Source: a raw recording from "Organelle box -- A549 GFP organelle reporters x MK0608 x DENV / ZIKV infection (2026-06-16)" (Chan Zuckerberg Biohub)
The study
Live A549 human lung adenocarcinoma cells, each well carrying one GFP organelle marker and one mCherry virus reporter, are filmed with or without dengue (DENV) or Zika infection, and with MK-0608 (an inhibitor of viral genome replication) or its solvent DMSO. With this marker the archive has uninfected and DENV-infected wells, each with DMSO or 30 uM MK-0608.

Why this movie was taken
It is one of 16 fields from well C2, DENV with DMSO (vehicle), in a systematic collection; it was not chosen for what it shows. Top left: GFP-TOMM20 (mitochondrial outer membrane), a maximum projection that may not span the full cell depth. Top right: label-free phase, one plane. Bottom left: mCherry pAL40, a DENV infection sensor; from general knowledge, such sensors are anchored in the endoplasmic reticulum and are designed to enter the nucleus once cut by the viral protease. Bottom right: merge, GFP green, mCherry magenta. Spinning-disk confocal, 0.353 µm per pixel, gamma 0.7, fixed contrast; bright parts can saturate. Four frames, at 0, 6, 12 and 18 h after the first; virus was added a few hours before filming, dose not given. Cells can move, divide or detach unseen between frames. Bleaching, drift and focus are uncorrected.

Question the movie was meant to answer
Do the sensor's location and the mitochondria's shape or distribution change over 18 h in this well, and if so in which cells and when?

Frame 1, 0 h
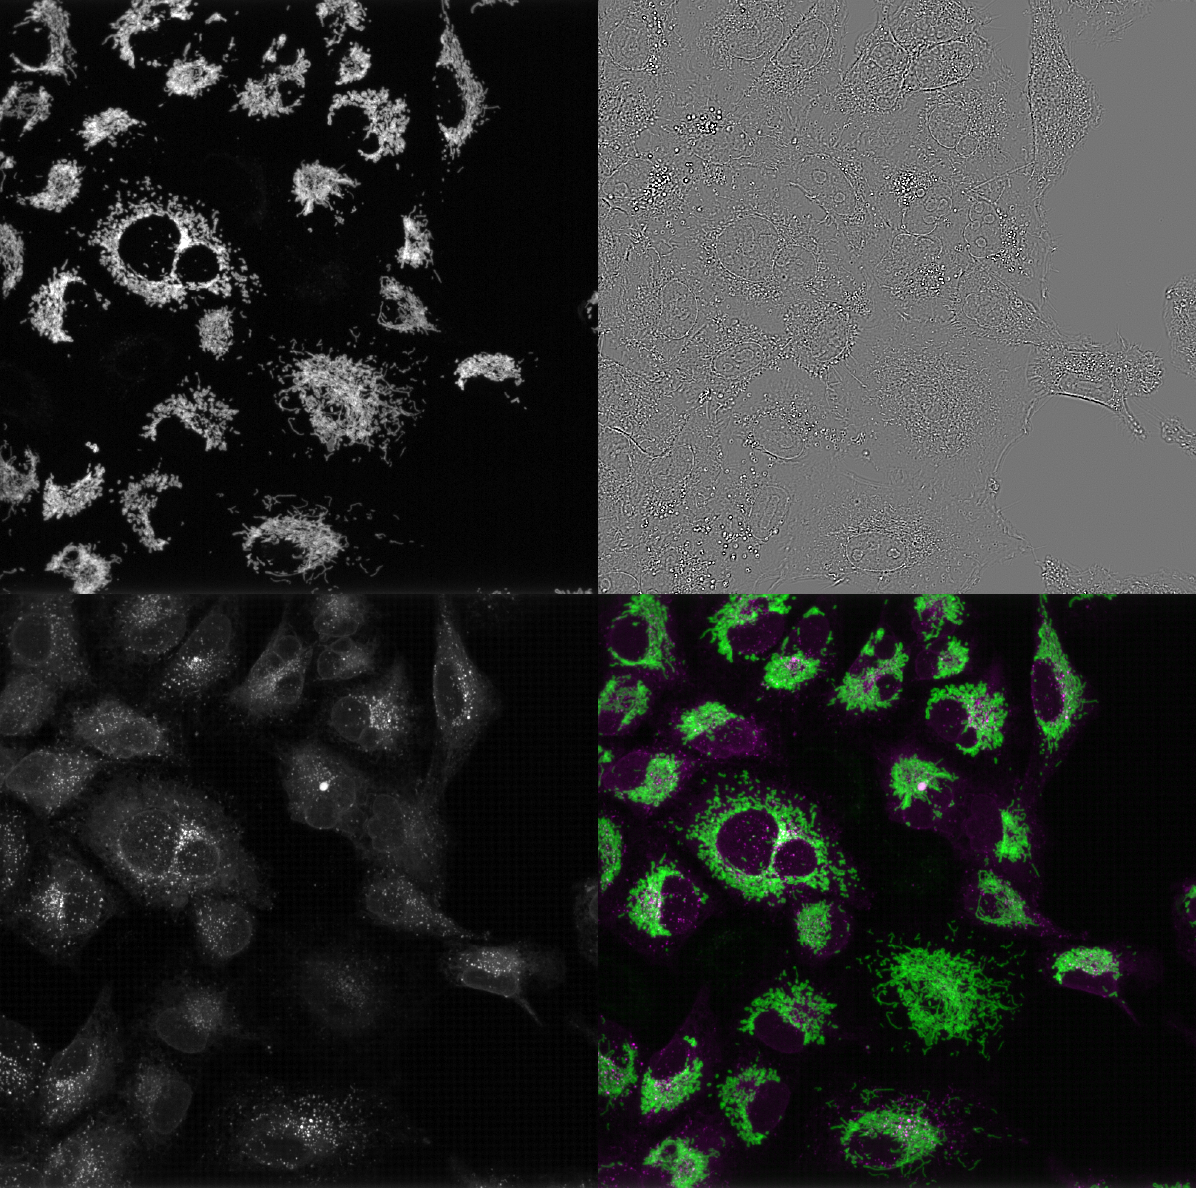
These A549 cells carry two reporters. GFP-TOMM20 sits in the mitochondrial outer membrane and outlines a network that fission and fusion constantly remodel and that microtubule motors position. The sensor, which by design is tethered to the ER, should release mCherry into the nucleus once dengue's NS2B-NS3 protease, made at ER membranes from translated viral RNA, cuts it. The movie thus asks whether protease activity appears, and whether mitochondria change in the same cells. In other work dengue has been reported both to elongate mitochondria, through NS4B and reduced Drp1 activity, and to fragment them, through mitofusin cleavage.

For now, no cell shows clear sensor release: nuclei are mostly as dim as or dimmer than the cytoplasm, several with a faint rim that fits nuclear-envelope/ER anchoring. That suits an early stage, before much protease accumulates, but cannot tell infected from uninfected cells. Juxtanuclear sensor puncta, and one very bright spot in a single cell, are probably mCherry held in lysosomes or aggregates.

Mitochondria already differ between cells. Many cells gather them on one side of the nucleus; a broad, flat cell spreads long filaments, while a large cell with two unequal nuclei holds shorter pieces around both. This baseline variety means later changes must be judged cell by cell.

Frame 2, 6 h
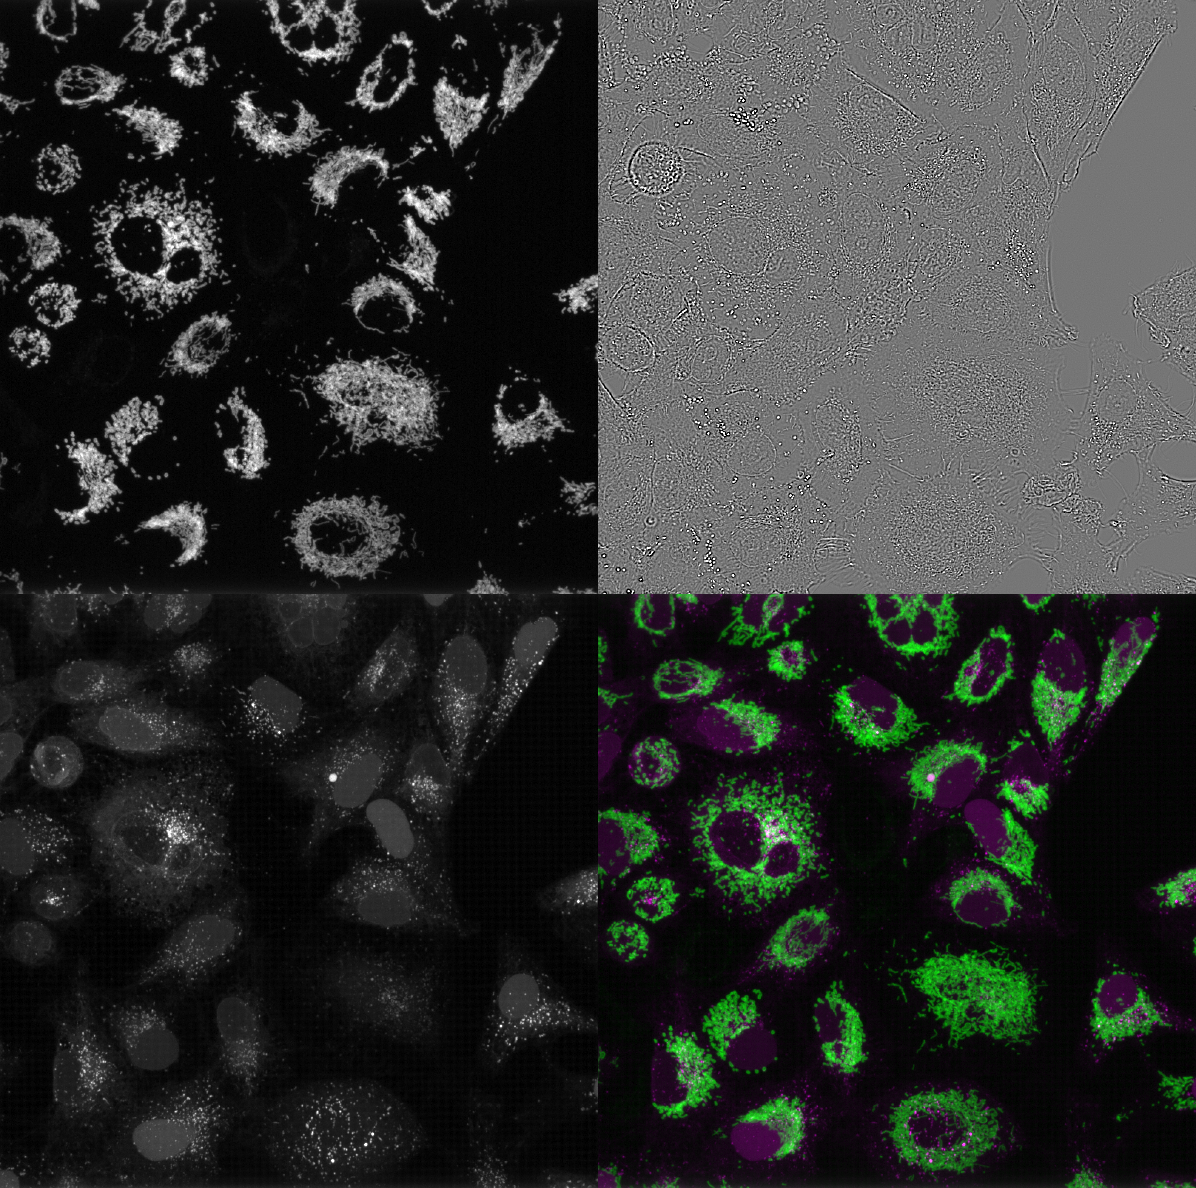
Dengue protease has probably become active in many of these cells between 0 and 6 h. Sensor mCherry now fills numerous nuclei above the level of their cytoplasm, as expected if NS2B-NS3 has cut it from its ER tether. The cell with the very bright spot is a clear case: its nucleus is now filled while the spot persists beside it. Nuclear signal varies between cells, fitting unsynchronised infection or unequal sensor expression. The large two-nucleus cell still has dark nuclei, and the broad cell with long filaments shows no clear release, so they may be uninfected, slower or poor reporters.

Mitochondria show no common response. Some sensor-positive cells hold dense crescents beside the nucleus, an arrangement already common at 0 h; one has short, beaded pieces along its nuclear rim. Conversely, the lower broad cell, if the same one, now rings its nucleus with shorter mitochondria without clear release. Rounded cells with sparse fragments could be dividing or stressed.

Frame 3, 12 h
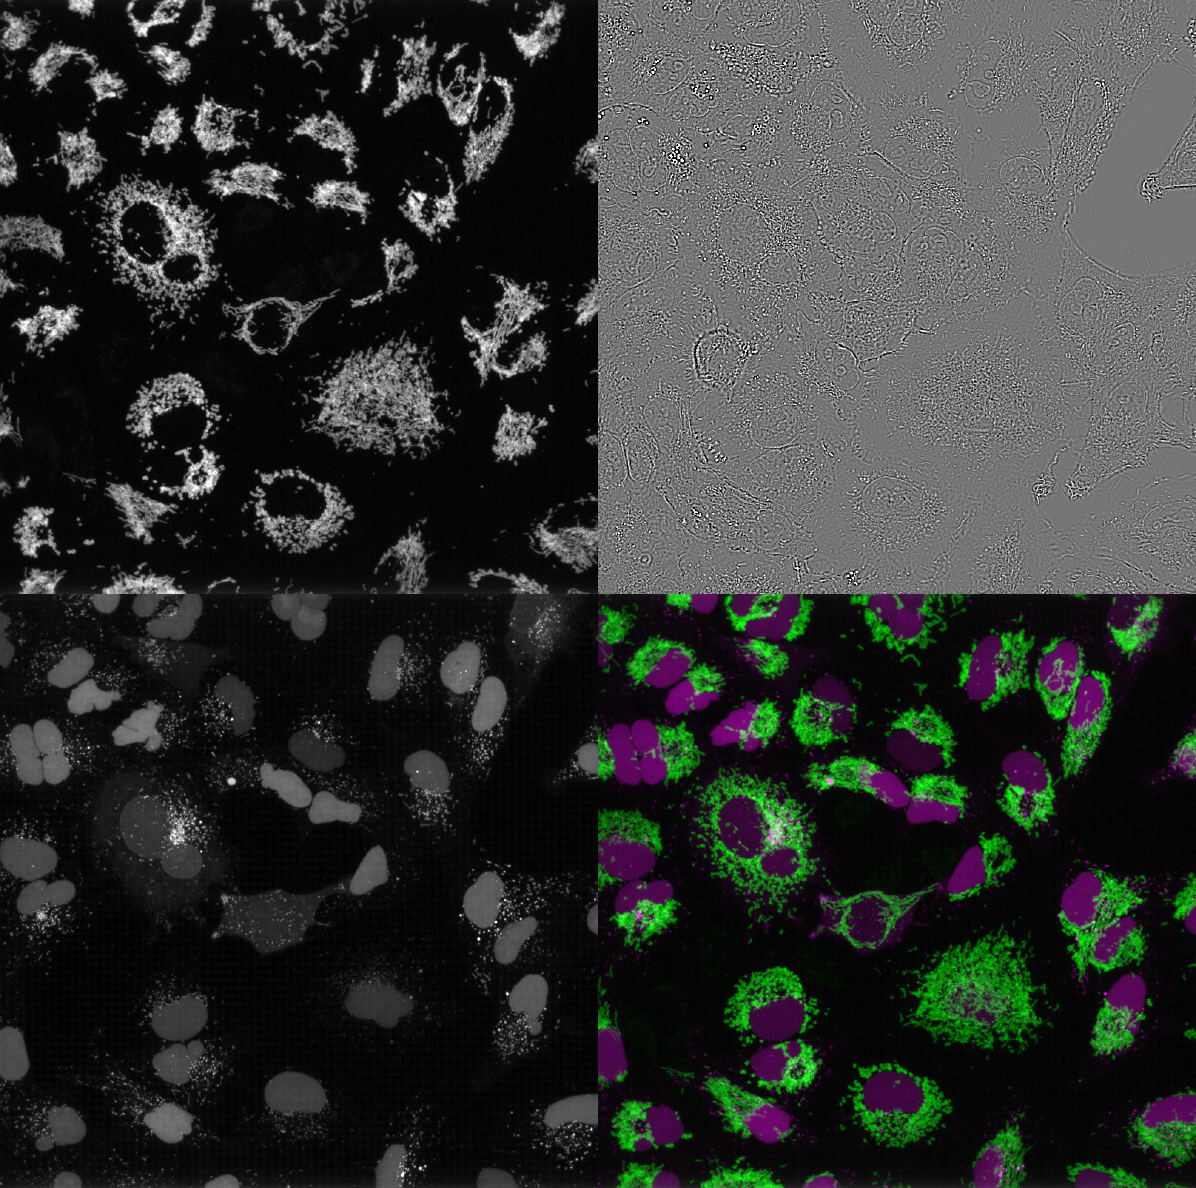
Dengue protease activity is now probably present in most cells of this field. Nearly every nucleus holds more sensor mCherry than its cytoplasm, and many are much brighter than before, as expected if cleaved reporter keeps accumulating; the bright-spot cell's nucleus is nearly three times as bright as at 6 h. The diffuse cytoplasmic sensor has meanwhile faded in most cells, leaving puncta, so the uncut ER pool is probably being used up. The two-nucleus cell and the broad filamentous cell, both unclear at 6 h, now have moderately filled nuclei, so later or slower release fits them better than no infection. A spindly cell is the clearest exception: smooth, rimless sensor fills its cytoplasm and nucleus almost equally. That could be cut mCherry not yet held in the nucleus as well as uncut reporter. Two cells near the upper edge also lack clear enrichment.

Mitochondria still do not follow one course. Many sensor-positive cells keep compact clusters beside the nucleus, several against indented or lobed nuclei, perhaps where crowded organelles or remodelled ER press on it. The lower broad cell, if correctly followed, now combines nuclear release with short, rounded, separate pieces. Yet the filamentous cell keeps longer mitochondria despite release, so protease activity does not dictate fragmentation. The spindly cell has long, thin filaments, but its stretched shape could explain them.

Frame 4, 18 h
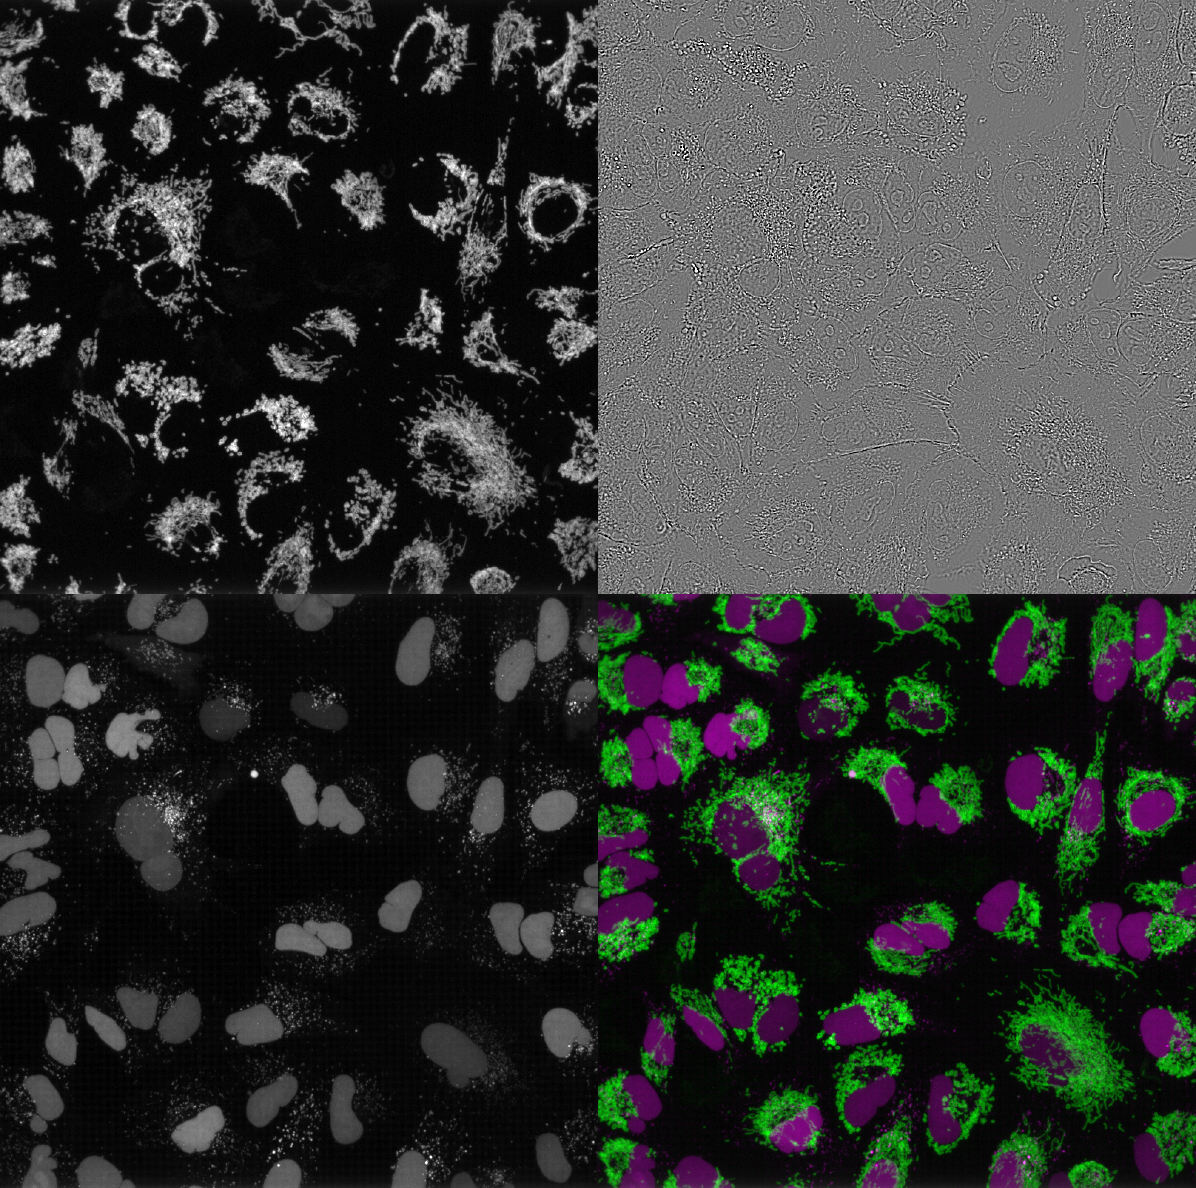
The sensor response now looks close to complete: almost every nucleus holds mCherry above its cytoplasm. Gains since 12 h are mostly modest, about 17% in the median nucleus that can be followed, and two dim nuclei do not gain at all. With little diffuse sensor left outside nuclei, the uncut pool may be nearly spent, leaving new synthesis to set the pace; a balance with loss of free mCherry is also possible. The two-nucleus cell still gains, its larger nucleus by nearly half, as its cytoplasmic sensor fades. The spindly cell is gone as such; near its place, perhaps the same cell or its progeny, lies a pair of strongly filled nuclei flanked by mitochondria, suggesting late nuclear accumulation. One granular cell near the upper edge still keeps diffuse sensor without a distinct filled nucleus, so the response is not universal.

Mitochondria still diverge. The two-nucleus cell masses them more to one side with some threads at its edge, but most remain short, so no clear lengthening has occurred. The filamentous cell, apparently shifted, keeps long mitochondria now massed on one side. Several sensor-positive cells lower down hold rounded, ring-like pieces, but crescents of such pieces were already there at 0 and 6 h, so they are not a late response. One nucleus near its mitochondrial cluster is more deeply lobed.

Sensor relocation is thus widespread, mostly by 12 h, without one matching mitochondrial change.

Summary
In A549 cells, the sensor is expected to stay on the ER until dengue's NS2B-NS3 protease, made at the same membranes, cuts it; freed mCherry then enters and collects in the nucleus. A similar ER-anchored reporter began moving about 8 h after dengue infection of U2OS cells (PMC9640912). GFP-TOMM20 follows mitochondria, whose shape reflects fission and fusion and whose position reflects transport.

At 0 h, nuclei were mostly as dim as or dimmer than cytoplasm, with some faint rims. By 6 h many nuclei had filled, to different degrees. By 12 h nearly all had, many much more strongly, while a spindly cell and two upper cells lacked clear enrichment. By 18 h filling was almost universal, with mostly modest further gain (median about 17% in followed nuclei); one upper cell stayed diffuse. Diffuse cytoplasmic signal faded while puncta remained, so the uncut pool was probably nearly spent.

Mitochondria were already diverse at 0 h, from one-sided clusters to rings of short pieces to broad filamentous networks, and they stayed so. Rounded pieces were present from the start.

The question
Sensor location clearly changes: release starts in many cells between 0 and 6 h and reaches nearly all by 12 h. The two-nucleus and filamentous cells respond between 6 and 12 h. In one uninfected field each with DMSO and MK-0608, nuclei showed no comparable progressive filling over 18 h, so the change goes with infection. In two infected MK-0608 fields few nuclei were strongly filled at 12 h but most were by 18 h. In these fields the inhibitor therefore goes with delay rather than absence of release, as might occur if incoming genomes make some protease or replication is only partly blocked. These are fields from single wells.

Mitochondria change only in single cells: the lower broad cell, if correctly followed, loses its long threads by 6 h and has rounded pieces at 12 h; the two-nucleus cell shifts its mitochondria to one side without clear lengthening; the filamentous cell stays mainly filamentous. No shared change accompanies release. A coarse branch-length measure shows no consistent trend over time and no clear difference from the uninfected fields, although subtle changes would escape it. Six-hour gaps leave timing coarse and many identities uncertain.

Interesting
1. Many nuclei are indented, lobed or closely paired at 12 and 18 h, often with mitochondria against the concavity. Crowded organelles or remodelled ER may press on them, or division may have failed. Lobed and paired nuclei also occur at 0 h and in uninfected fields, and filling makes shapes easier to see. One nucleus did become more lobed; a general increase is unproven. Test: a DNA and lamin label with ER and dsRNA staining, compared with uninfected wells.

2. Cells differ in when and how brightly they fill. The two largest fill late, but two cells with nuclei of ordinary size are dimmer still at 18 h, and nuclear area hardly predicts brightness. Starting sensor level or infection time may matter more than size; confidence is low. Test: frequent imaging, relating cell size and starting sensor level to release time, with viral RNA staining.

3. Rounded, ring-like mitochondria mark several lower cells from 0 h onward, before clear release, and similar forms occur in an uninfected field, while other strongly sensor-positive cells lack them. Local stress or high TOMM20 expression fits better than a late infection stage. The shapes are fairly sure, the cause is not. Test: a membrane-potential dye, endogenous TOMM20 and viral-protein staining in each cell.

